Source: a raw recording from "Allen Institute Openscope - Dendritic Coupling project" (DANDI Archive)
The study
The authors image visual cortical pyramidal neurons in awake, head-fixed mice, free to run on a wheel, at two depths at once. They ask whether coupling between apical dendrites and cell bodies depends on how well visual input matches predictions. Mice were habituated to Gabor sequences and natural movies, whose patterns were violated in later sessions.

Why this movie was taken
It is one excerpt of many recordings, not chosen for what it shows; here movies play in their habitual forward direction. Male mouse 635489 (Cux2-CreERT2;Camk2a-tTA;Ai93, 147 days), lateromedial visual area (LM). Layer 2/3 pyramidal neurons express GCaMP6f (brighter when calcium rises with activity). Left: nominal 48 µm, aimed at apical dendrites, may include upper somata. Right: nominal 185 µm, aimed at cell bodies. A bright cell can ghost at the same spot in the other panel. Movies: 'flower' 0.8-9.8 s; 'Touch of Evil' 10.8-19.8 s; 'worms' 20.8-29.8 s; 'Touch of Evil' 30.8-39.8 and 40.8-49.8 s; blank screen between. Recorded running speed is 0 throughout. Motion-corrected and denoised by the authors; acquired at 9.5 Hz, 3 raw frames averaged (about 0.3 s per frame), 160 frames, 50.17 s. Contrast is fixed but separate per panel; scale not recorded; orientation may be rotated or mirrored.

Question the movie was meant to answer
Does fluorescence in each plane change over time, where, and is any change related to the movies or to the other plane?

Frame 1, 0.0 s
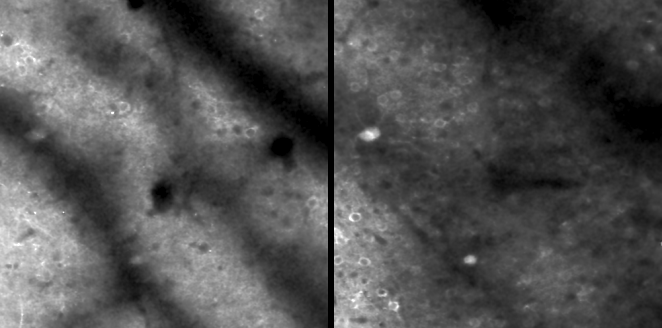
The excitatory network of layer 2/3 in area LM is seen here at two depths. Its pyramidal cells collect feedforward and local input mainly near the soma, while their apical tufts, reaching toward layer 1, receive much of the feedback that could carry predictions. Spikes and dendritic depolarization admit calcium, which GCaMP6f reports with a rise within tenths of a second and a slower decay. Each averaged frame therefore blurs individual spikes. The experiment asks whether tuft and soma signals move together, here while familiar movies run forward and predictions should largely hold.

At this moment the screen is blank and the mouse is still, so this is a pre-stimulus reference; one frame cannot separate resting fluorescence from activity. The shallow plane is mostly fine-grained neuropil, probably mixed dendrites and axons, with a few ring-shaped somata. Dark bands are probably shadows of surface vessels, and the round voids vessels passing through the plane. Deeper, many somata form dim rings because GCaMP6f is largely kept out of the nucleus, consistent with healthy, fairly quiet cells. Two deep cells are bright throughout, suggesting indicator-filled nuclei and possibly compromised health, rather than necessarily strong firing. Faint patches at matching shallow positions are probably their ghosts, not coupled dendrites.

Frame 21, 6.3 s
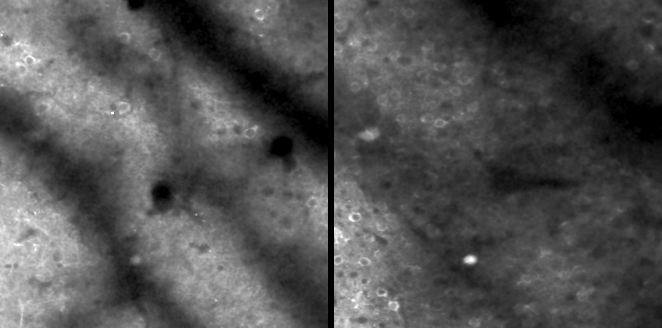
With the flower movie now playing, a few deep cells change their calcium while most of the network stays near its resting level. One of the two bright deep cells is already fading in the first frames: its excess signal falls smoothly, roughly halving by 1.9 s and levelling off near 4 s, as if a burst ended before the clip. The other jumps between 0.6 and 1.6 s, around movie onset, partly decays by 3 s and rises again at 4.4-4.7 s. This weakens my suggestion that they are simply indicator-filled: they may be, but their calcium still varies, probably through repeated firing with unusually slow clearance.

A third deep soma, previously indistinct, lights up at 2.5 s, peaks at 2.8 s and is nearly gone by 3.8 s, as expected of a brief spike burst. Two or three others flare singly between 3.8 and 5.4 s. Such sparse firing is typical of layer 2/3, although many single spikes go undetected in population imaging of this mouse line (PMC8060029). One presentation cannot separate visual from spontaneous activity.

One short shallow process lights up at 3.2-3.5 s, but the neuropil shows no widespread rise. The faint shallow patches above the two bright cells broadly follow them down and up, which supports ghosting rather than dendritic coupling.

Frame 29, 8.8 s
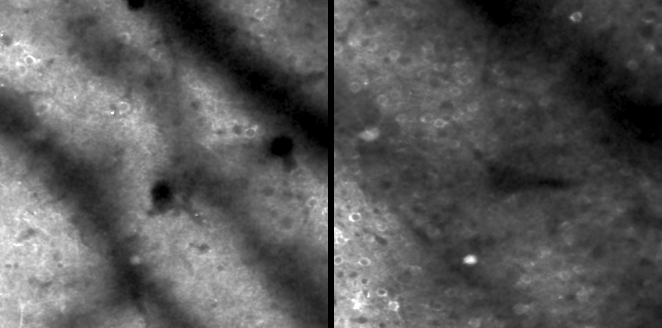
The network becomes more active at both depths in the last two seconds of the flower movie: from about 7.6 s the diffuse neuropil of the two planes rises together by 2-3%, and several cells fire on top of it. Thin shaded structures stay in place, so this is probably shared activity in many fine processes; in awake visual cortex, neuropil fluctuations are coherent over at least 200 µm (PMC5519560). A slight focus change remains possible.

One of the two persistently bright deep cells flares again at 6.9-7.3 s and decays by 8.5 s, which fits a new burst. Seven to nine deep sites are raised at once from 7.9 s. Among them, a cell beyond the vessel shadow rises at 7.9-8.2 s, dips at 8.5 s and is a clear ring again at 8.8 s, suggesting two bursts, and a clustered patch in the brightest deep region flares at 8.8 s. Another soma is visible only from 7.9 to 8.5 s.

In the shallow plane, a short chain of puncta beside a vessel lights up at 7.3-7.6 s and is gone by 7.9 s. Its beaded form suggests dendrite with active spines, or an axon with boutons. Its deep position stays dim, so it is unlikely to be a ghost, but its parent soma could lie elsewhere.

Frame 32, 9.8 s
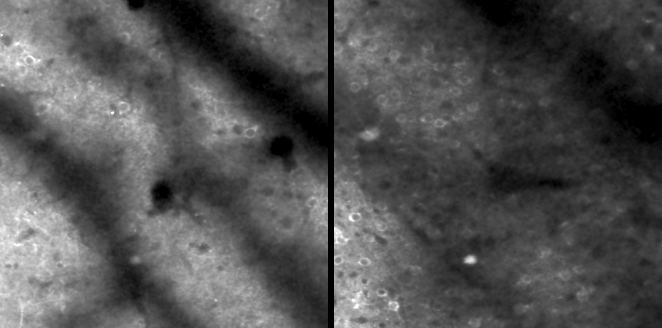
The field-wide rise peaks at 9.2 s at both depths, about 3-4% above its usual level, and a dendrite-like arbor becomes its brightest local part in the shallow plane. Beside a few shallow somata, branching processes that were faintly raised from 7.9 s brighten strongly at 9.2-9.5 s and are near baseline by 9.8 s. The branched shape suggests part of one dendritic tuft, or a few coactive axons. The deep position beneath stays dim, arguing against a ghost.

Separate deep cells fire in the same moment. One brightens at 9.2 s, remains visible at 9.5 s and is faint by 9.8 s; the ring beyond the vessel peaks at 9.2 s and fades by 9.5 s, and the clustered patch is fading by 9.8 s. Any of them could own the arbor only through an oblique dendrite, so this coincidence does not show soma-tuft coupling, although the shared diffuse rise does show the two depths moving together.

The neuropil and cell signals start to fall by 9.5 s, before the flower movie ends, so this is not an offset response. It fits a short episode of network activity followed by calcium clearance.

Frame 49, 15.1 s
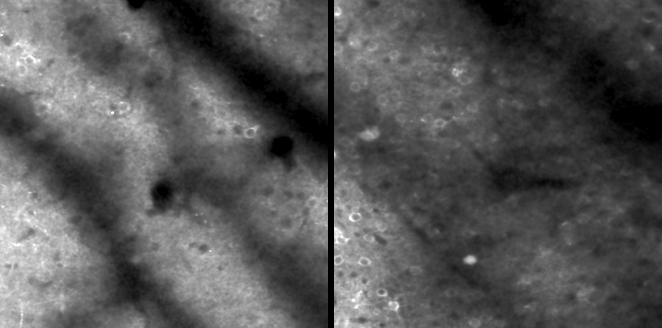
The layer 2/3 network crosses from blank screen into 'Touch of Evil' without a clear population response: both planes' diffuse fluorescence changes by under 1% on average in the first second, less than its ordinary wandering. A single deep soma does light up at 11.0-11.4 s and fades by 11.7 s; it could be responding to the onset, but one event cannot show that.

Isolated deep cells or processes fire later. A small patch near the dimmer of the two bright cells is raised at 12.9-13.6 s, and another deep site flares briefly at 13.9 s. From 14.8 s several neighbours become active together: two clustered patches among the ringed somata, probably somata with nearby processes, and cells at the deep plane's edge, with a diffuse glow around them. The planes keep their alignment while this happens, so these are calcium signals rather than tissue movement.

The brightest edge cell has a weak copy at the same shallow position, as a ghost would. The other sites have no clear shallow partner, so coupling remains untested.

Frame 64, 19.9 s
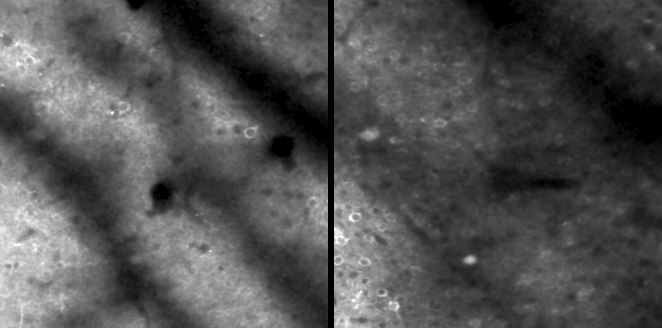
Layer 2/3 cells keep firing in small, changing groups through the second half of 'Touch of Evil'. The clustered patch lit at 15.1 s is gone by 15.8 s. A deep ringed soma in line with beaded processes then brightens at 16.7 s, peaks at 17.0 s and is back near its earlier level by 17.4 s.

In the shallow plane, a thin process, probably a dendrite, lights up at 16.4-17.0 s, and a ringed soma beside the vessel void brightens strongly at 16.7-17.0 s. Its deep position stays dark, so this is a genuine upper-layer cell. Neither lies above the deep ring, so the coincidence may be chance, a shared input, or an oblique dendrite.

At 18.0-18.6 s as many as eight deep sites are raised together, mostly cells in the densely labelled region plus a patch beside a ringed soma, while the diffuse signal of both planes rises by about 2%. This small shared episode is over by 18.9 s.

A small deep patch near the dimmer bright cell is raised at 19.9 s, just as the screen blanks. It lies apart from the site that flared at 13.3 s, and no population-wide change accompanies the movie's end.

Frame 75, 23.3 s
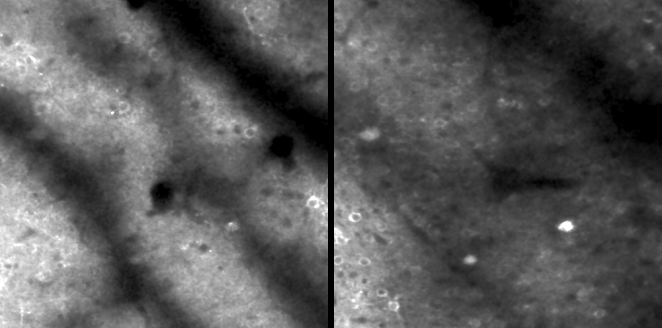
Activity across the layer 2/3 network surges at both depths about 2.5 s into 'worms'. The diffuse fluorescence of the two planes, slightly low until 22.7 s, rises together by about 4% between 23.0 and 23.3 s, while over a dozen separate shallow sites light up. Stable bright structures barely gain contrast, so this is not simply stronger illumination; it probably reflects brief calcium entry into many dendrites and axons.

Within it, a deep pyramidal cell fires strongly, probably a spike burst. Its soma is a dim ring through 22.7 s, is bright by 23.0 s and is among the brightest objects at 23.3 s, as expected of GCaMP6f's fast rise. A shallow patch at exactly the matching position is more likely a ghost than its tuft. A shallow ringed soma and adjacent processes are also bright at 23.0 and 23.3 s while their deep position stays dim, so this is genuine upper-layer activity.

Earlier activity was local. A neighbouring deep cell, already raised at 20.8 s, peaks by 21.1 s and has largely faded by 21.5 s. In the shallow plane, thin processes light up at 21.1 s, peak near 21.5 s and fade by 22.1 s, without a deep match. The 23.3 s coincidence could reflect shared drive, visual or internal.

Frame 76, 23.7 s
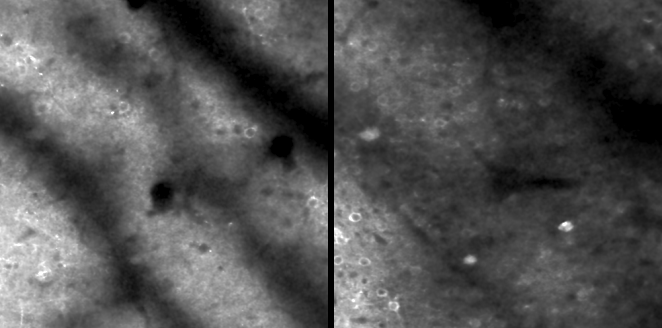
The brief network surge of 23.3 s is already ending while 'worms' continues: the diffuse fluorescence of both planes falls by about 4% within one frame, and many of the cells and processes that joined it lose calcium too. The deep cell that fired strongly remains bright, but its rim separates again from a darker centre, as expected when spiking stops and calcium is buffered and pumped out. Its matching shallow patch collapses at the same time; the punctum left there could be residual ghost or a real spine or bouton.

The shallow soma and its adjacent processes dim as well, as do a shallow cluster of puncta and a deep clustered patch. Neighbouring rings keep their shape and position, which argues against tissue movement. A fall shared by cells and diffuse neuropil at both depths favours brief common drive over unrelated bursts, although no tuft-soma pair is identified.

Meanwhile, another shallow soma brightens, with no change at its deep position, so local firing passes to a different upper cell as the wider activity subsides.

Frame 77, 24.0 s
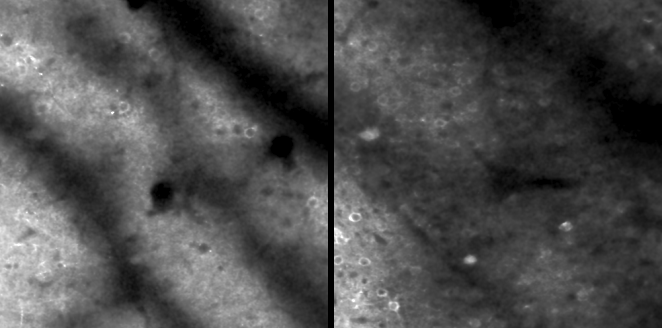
The layer 2/3 network is not just returning to rest but becoming quieter than before the surge. The diffuse fluorescence of both planes drops a further 2-3%, to about 3.5% below its usual level, while 'worms' continues. This fits reduced activity in many fine processes after the shared burst, perhaps through recruited inhibition or spent drive, though neither is visible here.

The deep pyramidal cell that burst at 23.3 s loses much of its remaining signal but is still brighter than its earlier dim ring. This fits spiking that has stopped or slowed, followed by calcium extrusion and buffering plus GCaMP6f's own slower unbinding. The punctum left at the matching shallow position disappears as that soma dims, making a residual ghost more likely than a separate spine or bouton.

In the shallow plane, the soma beyond the vessel void is back near its resting ring, and a cluster of puncta in the brightest neuropil fades. Most ringed somata keep their contrast against the dimmer background, so the change lies mainly in the diffuse signal. Similar decay kinetics could align the separate cell declines, but they would not by themselves carry the neuropil of both depths below its earlier level.

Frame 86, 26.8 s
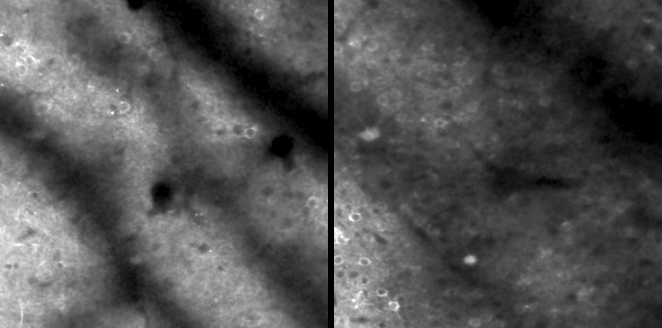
The network stays unusually quiet after the surge and then recovers. The diffuse fluorescence of both planes reaches its lowest level of the clip so far, about 4% below normal, at 24.9-25.2 s and climbs back to normal by 26.8 s, midway through 'worms'. A lull lasting over two seconds outlasts single-burst GCaMP6f decay, so it probably reflects a real dip in ongoing activity, though a slow focus change cannot be ruled out.

The deep pyramidal cell that burst at 23.3 s is only faint at 24.6 s and has reached background by about 25.2 s, which fits spiking that stopped, followed by extrusion and buffering. Nothing persists at the matching shallow position, as the ghost reading predicts.

A few deep cells still fire during the lull. A soma beside the vessel shadow lights up at 24.3-24.6 s, and a cell at the edge of the brightest deep region is raised from 24.6 to about 25.6 s, suggesting longer firing. As the neuropil recovers, faint shallow puncta near a vessel void become visible by 26.8 s, probably spines or boutons, without a deep counterpart. Visual drive and spontaneous change both remain possible.

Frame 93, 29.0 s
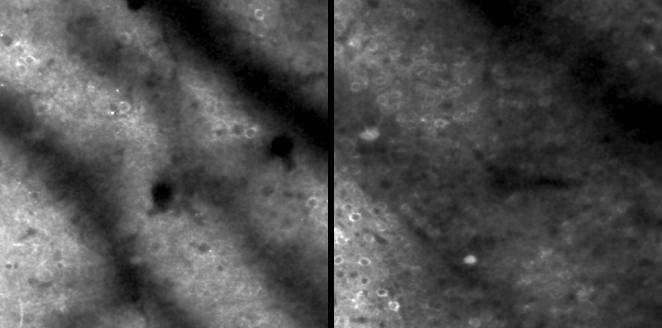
Layer 2/3 becomes mildly active at both depths late in 'worms', then falls quiet together. The diffuse fluorescence of both planes is about 1.5-2% above normal at 27.8-28.1 s and about 3% below it by 29.0 s, so the depths again rise and fall as one.

Within the rise, a deep pyramidal cell, unremarkable at 27.5 s, becomes one of the brightest objects in its plane at 27.8 s and is back near its surroundings by 28.4 s. This fits a short spike burst followed by rapid calcium clearance. Only a faint shallow signal accompanies it at the matching position, as a weak ghost would, so no vertically aligned tuft response is evident.

At 28.1 s the shallow branching processes beside the row of somata brighten again, at the place where an arbor was strongly active at 9.2 s, suggesting that the same dendrite or axons fire repeatedly. Shallow puncta elsewhere light up around 27.5-28.1 s, probably spines or boutons along active processes, and are gone by 28.4-29.0 s. Ringed somata mostly hold steady. Shared drive is likelier than coincidence for the diffuse change, but one presentation cannot tie it to the movie.

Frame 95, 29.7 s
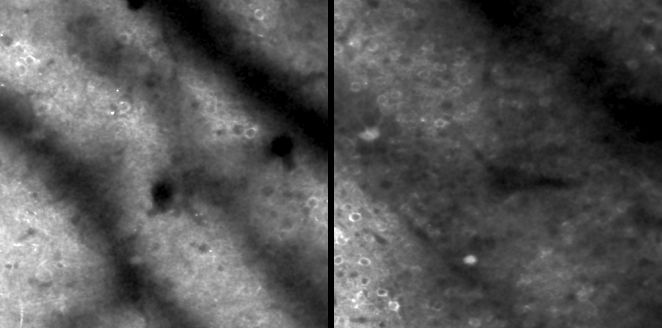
The neuropil of both planes brightens together in the last moments of 'worms', recovering from the lull at 29.0 s: between 29.0 and 29.7 s diffuse fluorescence climbs by about 4% in each, while the somata mostly stay quiet. Such a rise would fit weak calcium entry spread over many dendrites and axons, perhaps from shared or feedback input. Its equal size at both depths means it is not a tuft-specific signal, and a slight focus shift is still possible. It begins before the movie's end, so it cannot be called an offset response.

Within the shallow tissue, a ringed soma that is distinct at 29.0 and 29.3 s stands out less by 29.7 s because its surroundings have brightened. A few puncta, probably spines or boutons, brighten at 29.7 s. Neither has a clear deep partner, and no deep ringed soma bursts, so soma-tuft coupling remains unshown even though the two planes move together.

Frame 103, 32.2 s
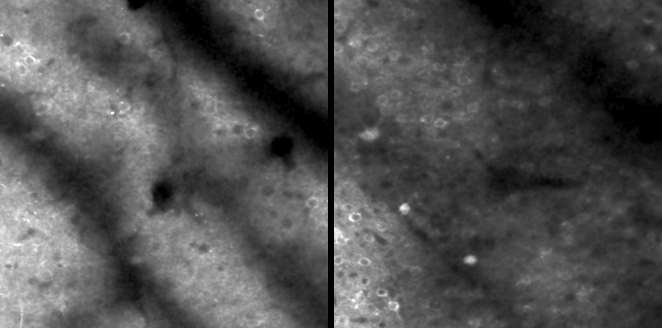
Two pyramidal cells burst in turn around the movie change, the first in the upper plane and the second in the deep one, while most other cells stay near rest. A shallow soma beyond the vessel shadow, a quiet ring at 29.7 s, is strongly bright at 30.0 s, peaks at 30.3 s, fades by 30.9 s and is nearly back to its earlier ring by 31.2 s. Its deep position stays nearly dark, so this is a genuine upper-layer cell. The timing fits a response to the end of 'worms', but one event cannot show that.

A deep soma beside the vessel shadow is faint at 30.9 s, just after 'Touch of Evil' starts, bright at 31.2 s, brightest at 31.6 s and falling by 32.2 s. This slower climb suggests repeated spiking for over half a second. A faint matching shallow patch is probably its ghost. Visual drive is plausible, but this cell was silent after the first showing began and had lit up weakly at 24.6 s during 'worms', so it is not tied to this onset. The two bursting cells are far apart, so the sequence does not show coupling. Diffuse fluorescence rises about 2% in both planes near onset, no more than its ordinary fluctuations.

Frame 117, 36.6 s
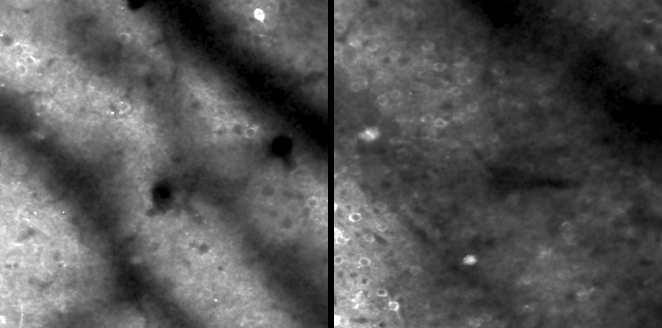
One upper layer 2/3 pyramidal cell now fires strongly about 5 s into this second showing of 'Touch of Evil', after a few quiet seconds. The shallow soma beyond the vessel shadow, the one that burst at 30.0 s, is a dim ring through 35.0 s, then is bright by 35.7 s and stays intensely bright through 36.6 s, with a short extension that is probably a proximal dendrite. Sustained brightness suggests a strong burst or repeated spiking. Its deep position shows at most a weak ghost, so the source is shallow. Having fired both just after 'worms' and now mid-movie, it looks less like a dedicated offset responder.

The deep soma active earlier has dimmed greatly by 32.8 s and almost vanished by 33.8 s, as calcium is cleared. Deeper activity then stays brief: a punctum peaks near 35.3 s, a soma among the rings rises at 35.7 s, peaks at 36.0 s and is nearly gone by 36.6 s, and one persistent bright cell flares at 36.6 s. The soma overlaps the shallow burst but lies far away, so coupling is not shown; a repeat near 46 s would support visual drive.

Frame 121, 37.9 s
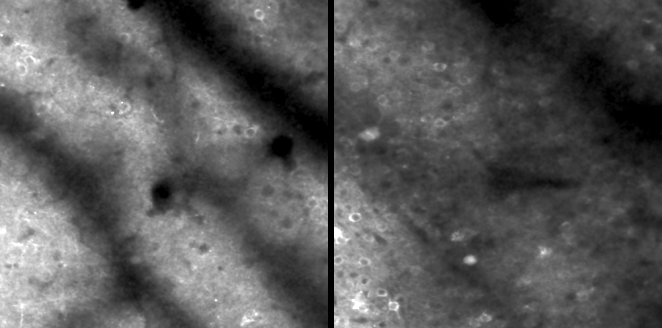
Layer 2/3 shifts from one dominant firing cell to a brief field-wide episode about 7 s into 'Touch of Evil'. The upper pyramidal cell that burst at 36.0 s has stopped or slowed its spiking: its soma dims by 36.9 s, falls further by 37.2 s and is again a dark-centred ring by 37.9 s, as calcium is cleared. One persistent bright deep cell also loses its rise.

A deep patch and a small shallow neuropil cluster then begin to brighten at 37.5 s. By 37.9 s about five deep patches, probably somata with nearby processes, and about ten shallow sites, mostly thin dendrites or axons, are raised. At the same time the diffuse fluorescence of both planes rises to nearly 4% above normal, as in the surge at 23.3 s. Neighbouring rings keep their place and shape, which argues against tissue movement.

Such a grouped rise favours shared visual or internal drive over coincidence. The brightest sites do not match vertically, arguing against ghosts, but no tuft-soma pair is identified. Recurrence near 47.9 s would favour visual drive.

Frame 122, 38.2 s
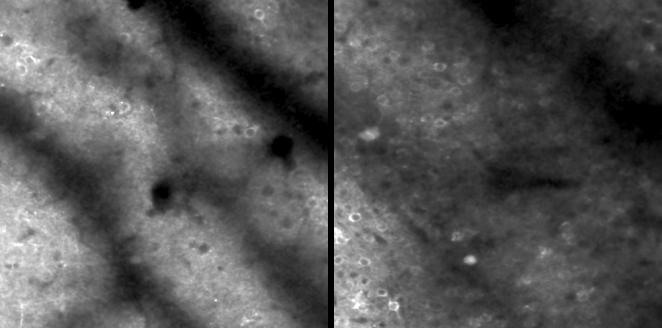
The brief multi-site episode is already ending, about 7.5 s into 'Touch of Evil': the diffuse fluorescence of both planes falls by nearly 3% within one averaged frame, and many of the active sites fade with it. In the shallow plane, most thin processes lit at 37.9 s disappear and the small neuropil cluster weakens, while one neighbouring process brightens instead. The upper cell that burst at 36.0 s remains a dark-centred ring. Losing signal this fast fits only a few spikes or a short local dendritic event, since small, thin processes clear calcium quickly.

Because the diffuse fall is the same at both depths, weak activity in many dendrites and axons probably accompanied the episode throughout the field, although a slight focus shift could look similar.

Deep patches fade less completely: the one close to a persistent bright cell is still raised, probably because somata clear calcium more slowly or because it fired later. Most rings hold steady. A shared decline supports common drive, but still identifies no tuft-soma pair.

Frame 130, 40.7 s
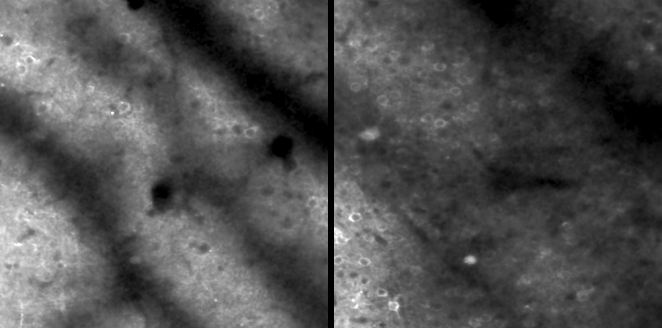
A single deep pyramidal cell bursts near the end of 'Touch of Evil', and the network then settles as the screen blanks. The soma, a dark-centred ring with short processes at 38.5 s, brightens by 38.8 s and is intensely bright across its whole body at 39.1 s. It has weakened by 39.4 s and is a ring again by 39.8 s. This fast rise and fall fits a short spike burst followed by calcium clearance. No shallow signal appears at its matching position, so tuft coupling is not shown. A repeat near 49.1 s would favour visual drive.

Beside it, a curved rim around a neighbouring dark cell body lights up at 39.8-40.1 s and fades by 40.7 s, probably that neighbour or a process passing it. The upper cell that burst at 36.0 s brightens modestly again at 39.8 s, then falls to a dim ring by 40.7 s, probably after a few more spikes.

The earlier deep patches go out in turn, most by 38.5 s. Neither plane shows a rise when the movie ends; instead diffuse fluorescence drifts down by nearly 4% in both between 39.1 and 40.7 s, starting before the blank.

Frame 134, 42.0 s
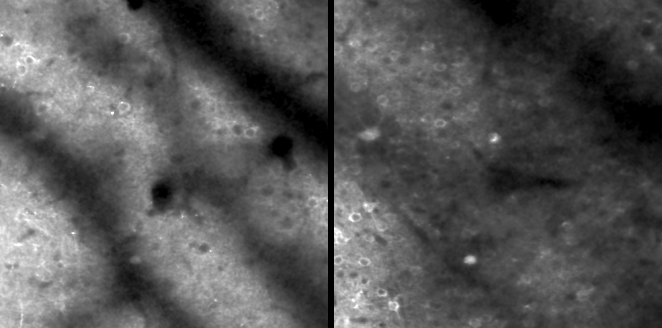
Layer 2/3 enters the third showing of 'Touch of Evil' during a lull, then becomes more active about a second in. Both planes' diffuse fluorescence is about 2% below normal at 41.0 and 41.3 s, with no immediate onset response, and climbs together to nearly 2% above it by 42.0 s. This could be a delayed visual response or the recovery of ongoing activity; the shift resembles others that occurred away from onsets.

A deep pyramidal cell near the narrow vessel shadow appears at 41.7 s and is bright at 42.0 s, a climb that fits repeated spiking or a burst still building. No clear signal appears at its matching shallow position. Its delay resembles that of the deep soma active from 31.2 to 31.9 s in the second showing, but it is a different cell, and neither cell fired early in the other's showing or in the first. This argues against a reproducible early response.

At 42.0 s a deep soma beside a ringed cell also lights up, along with a few shallow puncta, probably spines or boutons. They lie far apart, so shared drive is possible but tuft-soma coupling is not shown.

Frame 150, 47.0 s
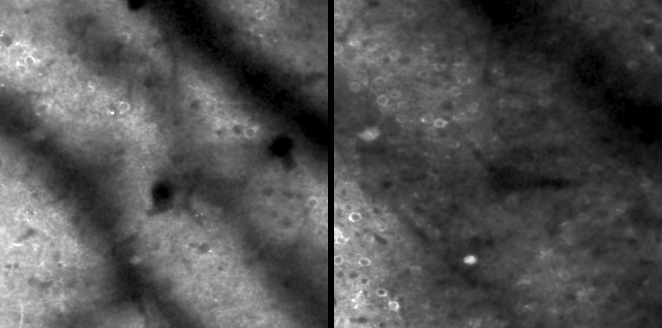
Layer 2/3 stays in a more active state through the middle of this third 'Touch of Evil' showing: the diffuse fluorescence of both planes remains 1-4% above normal from 42.3 to about 45.8 s, peaks at 44.5 s and falls back by 47.0 s. Brief deep bursts ride on it. The cell near the narrow vessel shadow has lost most of its calcium by 42.9 s, when another deep soma among the rings is bright; that one has largely faded by 43.5 s.

The persistent cell that flared at 6.9 s climbs from 42.9 s and jumps at 44.5 s, probably through extra spikes, and its shallow ghost brightens with it. Separate shallow puncta, probably spines or boutons, light up then and mostly fade by 45.4 s.

At 45.4 s three deep somata are bright together, two among the rings and one farther off, and they fade by 46.1-46.4 s. Their coincidence fits shared visual or local drive, but no strong shallow partners appear. The upper cell that burst at 36.0 s is only a dim ring at 46.1 s, the equivalent movie moment, so that burst was not reliably movie-locked; spontaneous activity or trial-to-trial variability is likelier.

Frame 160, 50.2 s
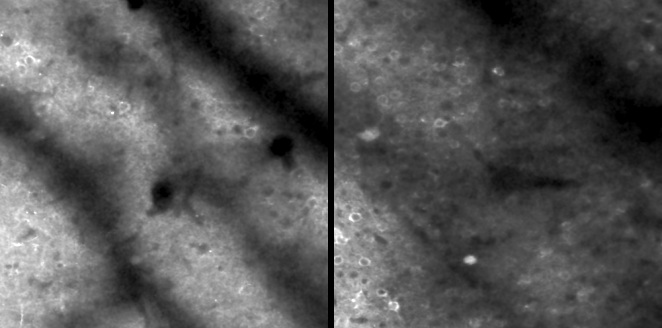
Layer 2/3 has another brief multi-site episode about 7 s into this third 'Touch of Evil' showing, near the 37.9 s equivalent, but with different cells and without the nearly 4% diffuse rise of that earlier episode. A deep ringed cell beside beaded processes is much brighter at 47.6 and 48.0 s, and bursts again at 48.9-49.2 s. A second deep soma rises at 47.6 s and peaks at 48.0 s with a fainter neighbour, then falls quickly.

The timing gives little support to movie locking. The ringed cell did fire about 6 s into the first showing, at 17.0 s, but was silent at this point in the second; the second soma had fired at 36.0 s, a different moment of the movie. The cell that burst at 39.1 s does not repeat at 49.1 s.

A thin shallow process with two bright groups lights up at 47.6-48.3 s, strongest at 48.0 s. It lies near, but not directly over, the second deep soma, too far displaced for a ghost, so it is a candidate for coupled tuft activity. Yet it stayed dark when that soma fired at 36.0 s, which weakens the case.

From 49.9 s, as the screen blanks, another deep soma and some shallow processes brighten while both planes' diffuse fluorescence rises by about 2.5%. Earlier movie endings showed falls or little change, so this is no consistent offset response.

